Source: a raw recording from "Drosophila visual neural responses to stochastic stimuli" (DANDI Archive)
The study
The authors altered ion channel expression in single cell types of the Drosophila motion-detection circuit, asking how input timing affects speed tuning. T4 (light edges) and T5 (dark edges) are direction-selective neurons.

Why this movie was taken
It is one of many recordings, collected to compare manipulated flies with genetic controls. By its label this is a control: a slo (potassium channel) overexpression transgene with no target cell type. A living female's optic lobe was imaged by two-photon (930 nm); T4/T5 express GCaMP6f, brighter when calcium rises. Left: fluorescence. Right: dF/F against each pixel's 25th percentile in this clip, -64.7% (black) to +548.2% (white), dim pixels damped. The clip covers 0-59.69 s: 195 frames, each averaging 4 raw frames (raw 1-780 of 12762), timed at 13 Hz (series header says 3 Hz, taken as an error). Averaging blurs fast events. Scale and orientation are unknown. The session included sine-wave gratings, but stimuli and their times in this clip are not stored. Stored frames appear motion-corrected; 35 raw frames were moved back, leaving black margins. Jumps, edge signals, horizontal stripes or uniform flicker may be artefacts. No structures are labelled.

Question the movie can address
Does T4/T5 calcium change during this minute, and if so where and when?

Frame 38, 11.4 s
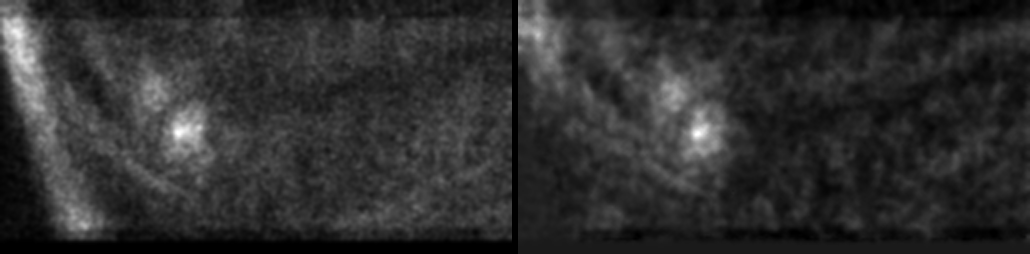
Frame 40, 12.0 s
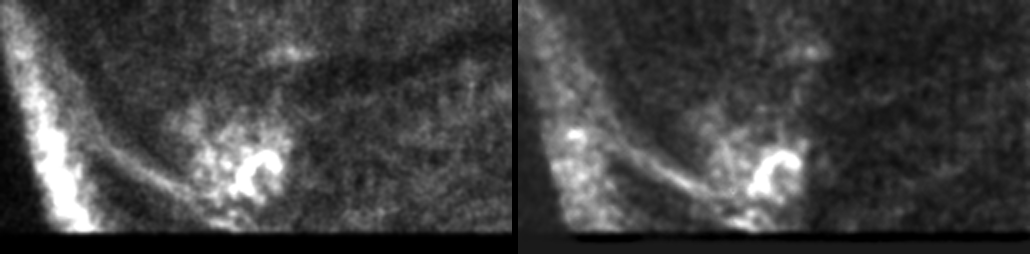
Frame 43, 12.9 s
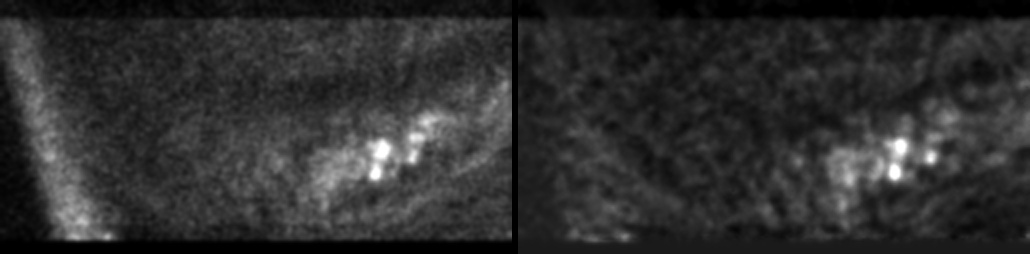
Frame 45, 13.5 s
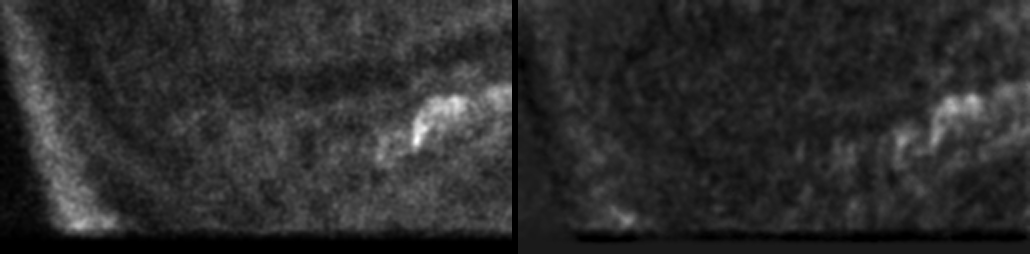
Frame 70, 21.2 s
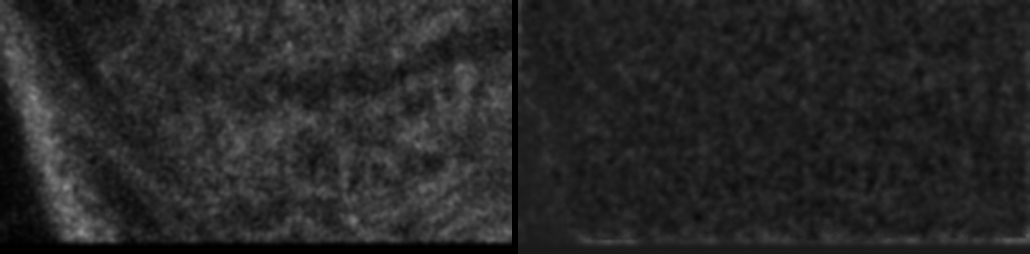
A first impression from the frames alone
Strip and neuropil keep the same place-to-place match whichever way the wave runs. In the outward wave, the strip's band-side end peaks at 11.7 s with the inner cluster. Its opposite end is bright at 12.0 s, when activity has moved to the hook farther out. In the inward wave the pairing runs backward: the strip's far half is bright at 33.8 s with the V-shaped group near the hook's distance from the strip, then its middle at 34.2 s as the neuropil peak moves inward. At 34.5-34.8 s the band-side end is brightest while the neuropil fades. This is what two retinotopic maps of one stretch of visual space would do. It also suggests the strip in this plane maps only the inner part of the neuropil's field, since the strip is finished or silent while outer processes are active. A fixed delay from one sheet to the other would shift the pairing in opposite senses for the two directions, so any lag between dendrites and terminals could be measured here. Retinotopy of T4/T5 is established; that these two sheets are matched maps is inference.

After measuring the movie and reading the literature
Fly motion-detector strip and neuropil map space together
In one fly, in two sweeps of opposite direction, calcium waves ran together along a thin strip and the inner part of a nearby neuropil with no measurable delay, roughly as the known wiring of T4 cells predicts, though the match was imperfect and could not be tested in other flies.

What could not be tested comes first. The stimulus, the identity of the two sheets, the unaveraged frames and later passes are not available, and in none of five other movies could the pairing be examined. The claim concerns one fly and two sweeps.

T4 cells detect moving light edges. Their dendrites lie in the innermost medulla layer and their terminals in the lobula plate, and axons between these neuropils do not cross, so the order of visual space is kept (PMC6797552). A section through both sheets should show an edge sweeping them together, whichever way it moves.

In the first sweep, strip activity descends from y 41 to 193 while neuropil activity moves outward from x 176 to 322. In the other sweep both reverse. Response time follows position in both sheets and changes sign with direction. Matching strip to neuropil separately in each direction, 10 of 13 strip segments keep their partner within 20 px; RMS is 21 px against 54 px for permuted order. Partners lie at about x 165-280 of a field reaching about 460, so the strip covers only the inner part. The measured lag is 0.024 s (-0.013 to 0.065) and varies between -0.015 and 0.047 s with analysis choice.

Several measurements go against a clean map. Three segments shift by 35-44 px. In the inward sweep the whole strip rises at frames 108-110 while the neuropil wave is still farther out, so the first reader's 'silent strip' holds in one of two waves. A fifth event near frame 190 lights the strip without an ordered neuropil wave. Clipping bright values weakens the match, and stronger clipping removes it for want of data.

Could processing produce this? Brain displacement does not: the second wave is displaced alike and the strip stays dark, and vertical re-registration keeps the pairing. Averaging four raw frames blurs timing: simulated single-site delays of 0.05-0.2 s are recovered on average, with a scatter of 0.06-0.09 s, so averaging cannot create a reversal but does limit the lag to 'under about 0.1 s'. The excerpt gives one sweep per direction. A single plane hides out-of-plane dendrites, which may cause the early rise.

The strip's near-silence in waves two and four suggests dark edges carried by T5 and a T4 dendrite layer in the strip; this is inference. Neuropil waves at similar times in three of five other flies, judged by eye, point to a shared stimulus. The finding illustrates known organisation. What remains new is a single functional example, loosely bounded in time.

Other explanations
1. Brain movement brightens the strip: under 5%; similar displacement in wave 2 leaves it dark, and vertical re-registration keeps the pairing.
2. Two regions swept at about the same time but not the same cells: about 15%; nothing here separates this from the main reading.
3. Spontaneous travelling wave: under 3%, since times and reversal recur in other flies.
4. Chance agreement of two smooth profiles: unlikely against permuted order (p about 0.0001), but any two monotonic sweeps that reverse would score well, so this supports common order more than a fine-grained map.
5. A true dendrite-to-terminal delay below about 0.1 s: not excluded.
6. Early strip rise from out-of-plane dendrites, other T4 subtypes or a light onset: undecided.

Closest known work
Nearest: PMC6797552 (opened, passages read): EM of the second optic chiasm; medulla-to-lobula-plate axons do not decussate, T4 is ME=LOP, retinotopy conserved. Same: matched maps. Differs: anatomy, no activity. What is left as new is only a functional illustration in one fly, two sweeps, with a loose bound on lag.
PMC12488493 (opened, passages read): T4 takes input in M10 and projects to lobula plate layers; columnar inputs preserve retinotopy. Differs: no simultaneous imaging of the sheets in the passages read.
PMC5582866 (opened, passages read): T4 ON, T5 OFF, one layer per direction. Differs: tuning, not pairing of sheets.
PMC5047565 (opened, passages read): calcium imaging of T4/T5 terminals by direction. Differs: terminals only.
Simultaneous strip-to-terminal pairing was not found in six topic searches, which cover titles and abstracts of open papers only.

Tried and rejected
Half-rise times as the lag measure: broken by the early strip rise in wave 3. Motion as the cause: rejected with wave 2 as control and by vertical re-registration. Only vertical displacement was corrected, from the dark band, whose position is noisy. Replication of the pairing: no other opened movie has an active strip and neuropil in view. The decisive tests could not be run: unaveraged 13 Hz frames, later passes in the same recording, stimulus times, and labels for the sheets.

